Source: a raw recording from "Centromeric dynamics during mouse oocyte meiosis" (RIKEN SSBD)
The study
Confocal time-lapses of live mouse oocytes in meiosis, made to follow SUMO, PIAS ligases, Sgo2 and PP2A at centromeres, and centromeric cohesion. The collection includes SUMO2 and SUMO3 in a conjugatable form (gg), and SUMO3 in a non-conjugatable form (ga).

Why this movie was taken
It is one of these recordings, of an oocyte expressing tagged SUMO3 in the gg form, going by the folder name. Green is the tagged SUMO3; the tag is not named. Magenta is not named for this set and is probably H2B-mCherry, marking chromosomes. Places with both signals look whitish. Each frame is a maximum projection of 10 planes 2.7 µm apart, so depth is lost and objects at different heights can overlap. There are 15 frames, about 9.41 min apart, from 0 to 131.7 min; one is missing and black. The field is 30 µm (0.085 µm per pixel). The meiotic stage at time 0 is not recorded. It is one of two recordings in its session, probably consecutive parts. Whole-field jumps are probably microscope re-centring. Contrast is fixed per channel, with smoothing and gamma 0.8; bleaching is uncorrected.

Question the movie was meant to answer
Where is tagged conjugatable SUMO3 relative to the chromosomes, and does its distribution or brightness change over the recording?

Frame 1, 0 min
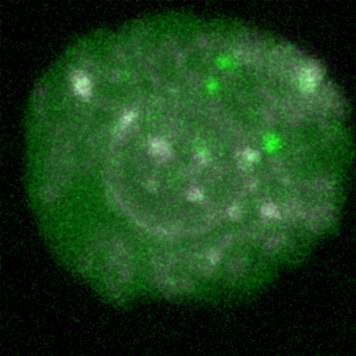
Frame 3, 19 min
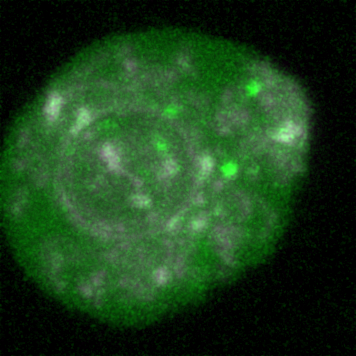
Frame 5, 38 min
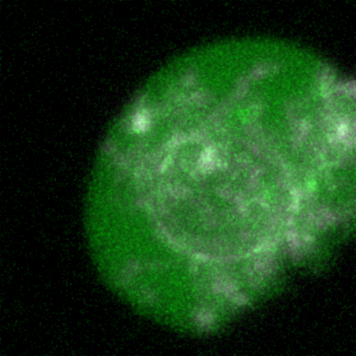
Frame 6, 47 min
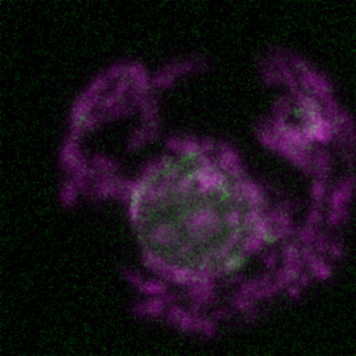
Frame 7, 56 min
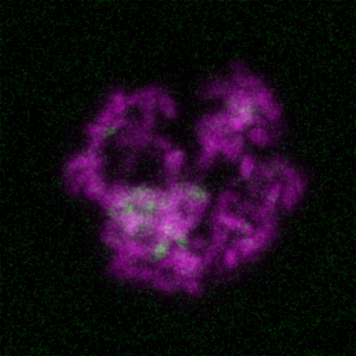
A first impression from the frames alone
SUMO3-rich nuclear foci weaken before envelope breakdown while chromocentres keep their SUMO3. Seen: four compact foci keep their identity to 28 min. At 38 min they are weak, spread or missing, yet the nuclear edge still holds SUMO3 and several chromatin clumps stay bright. Nucleoplasmic SUMO3 is brighter at 38 min, so bleaching cannot explain a selective loss. Inference: condensates or local conjugates dissolve early in resumption, perhaps through kinase activity or SENP action, before the nucleus mixes with cytoplasm. A depth change between frames is the main alternative. The brighter background also lowers focus contrast, but would not spread the foci.

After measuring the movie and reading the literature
SUMO spots fade just before nucleus opens
In one live mouse egg cell, all four of the brightest spots of the small protein tag SUMO3 lying away from the DNA lost about half their signal over background within about ten minutes, in the last picture before the nuclear contents escaped, while most SUMO3 spots on dense DNA changed less.

The claim needs a second conjugatable-SUMO3 oocyte filmed through nuclear breakdown, and full z-stacks. Neither is available: four of the five other movies opened begin after breakdown. What follows is one oocyte and four spots.

Before its nucleus opens, this oocyte carries bright SUMO3 spots on dense chromatin and four strong ones away from it. The four fade in the last intact frame. Counted without deciding which is which, the four strongest chromatin-poor contrasts go from 147, 144, 106 and 103 at 28 min to 74, 45, 44 and 42 at 38 min. Matched by hand, 4 of 4 keep 0.41-0.55 of core signal, against 0.72 or more in all twelve earlier steps, and their absolute brightness drops too.

Chromatin-linked spots do better but not by every measure. Core ratios of four are 0.75-1.24, inside their earlier range; with a wider aperture two of them, one at the field edge and one changing shape, fall to about 0.6, as far as one free spot. If partial chromatin overlap is tolerated, the free spots' loss is smaller (74, 64, 59, 45). So fading is firm and selectivity is likely, not proven.

Could the recording have made it? Unchanged 28-min spots merged into the 38-min image would still stand out, chromosome detail is equally sharp, and bleaching cannot accompany a brighter nucleoplasm. The projection is the main risk. Independent drop-out between planes makes a joint fall this large at most 0.5% likely in simulation, but a coordinated shift or loss from the stack is not covered. Matching into frame 5 is off by 8-38 px, and one spot's identity was doubtful earlier.

The nuclear edge is sharp at 38 min and the SUMO3 pool is gone at 47 min. The fading therefore falls within one interval of barrier loss; early leakage of small factors remains possible, and 'early in resumption' is too strong.

The one non-conjugatable oocyte followed through breakdown has persistent chromatin-linked spots but no strong chromatin-poor ones at the strict cutoff. With one oocyte per construct this only suggests that the free spots need conjugation. It also shows that a chromatin-linked signal need not be conjugates.

Dispersal or SUMO loss is the best reading, about 65%. The kinase or SENP cause is untested and the bodies are unidentified. The nearest opened paper (PMC9194678) describes SUMO's places in mouse oocyte nuclei but, in the passages read, not this timing. Loss of nuclear bodies at M-phase entry is an ordinary kind of event (established knowledge). The probable source paper could not be read.

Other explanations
(a) Plane drop-out (small foci between planes 2.7 µm apart). For: about 1 µm foci and a moving nucleus. Against: in a simulation with independent phases, all four falling below 0.56 has probability at most 0.5% for axial widths of 1.5-4 µm, and widths that would allow it make the steady earlier frames unlikely. The simulation does not cover a coordinated depth shift. About 12%.
(b) Foci shifted out of the stack or field, with frame-5 peaks being other objects. For: nucleus and nucleolus move; 162 edge pixels in frame 5; the planes span about 24 µm, similar to the nucleus. Against: landmark predictions lie inside the field, foci are spread over the nucleus, and chromocentres and nuclear edge stay in view. About 15%.
(c) Real but not selective: all SUMO3 foci decline and small ones fall more. For: R and S at 9 px, and a decline of top chromatin-linked contrasts of about 6-25%. Against: core signal and absolute brightness. About 25% as a qualification; it does not exclude dispersal.
(d) Background compression: transplant test against; contributes a little. Bleaching: nucleoplasm brightens; under 2%.
(e) Early leakage of the envelope accompanies the fading. No gross loss of tagged SUMO3 at 38 min, but entry of small factors is not excluded. This competes with the word 'before' only.

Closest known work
Nearest opened: PMC9194678 (passages). Same: mouse oocyte nuclei; SUMO in nucleoplasm, on peri-centromeric heterochromatin and as dots in the nucleolus with PML clients; stress moves SUMO to SC35 speckle compartments; endogenous PML bodies absent. Differs: fixed staining of SUMO; no loss of chromatin-free SUMO foci timed against envelope breakdown in the passages read. What is left as new is that timing, in one oocyte.
PMC9424315 (passages): chromatin-free liquid-like droplets (speckles, Cajal bodies, TDP-43) in mouse oocytes, candidates for these bodies; not SUMO, no dispersal before breakdown in the passages read.
PMC4616058 (passages): SENP3 is nuclear near the nucleolus and needed for timely GVBD; knockdown lowers SUMO-2/3 conjugates; no foci dynamics read.
PMC8138125 (passages): review, SUMO can drive assembly or disassembly of nuclear bodies; not oocytes.
PMC11354524 (abstract only): induced PML bodies persist in the cytoplasm after breakdown, a contrast.
PMC13649554 (abstract only): retained SP100/PML bodies perturb mitosis in somatic cells.

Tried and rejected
Tested and not sufficient: bleaching (nucleoplasm rises), contrast compression (transplant), general blur, clipping (A only; makes the loss look smaller), magenta cutoff, independent plane drop-out (simulation). Magenta bleed-through does not make the foci: almost no magenta rise there, and bright late chromosomes give little green.
Went against the reading: wide-aperture ratios of R 0.59 and S 0.62 beside B 0.59; frame-5 contrasts up to 74/64/59 with looser cutoffs; no consistent widening of fits; registration errors of 8-38 px; B had already fallen to 0.72 between frames 2 and 3. Foci were picked by eye from the brightest, so the identity-free count was added. Four later-stage movies could not test the claim. One search was refused at the limit.

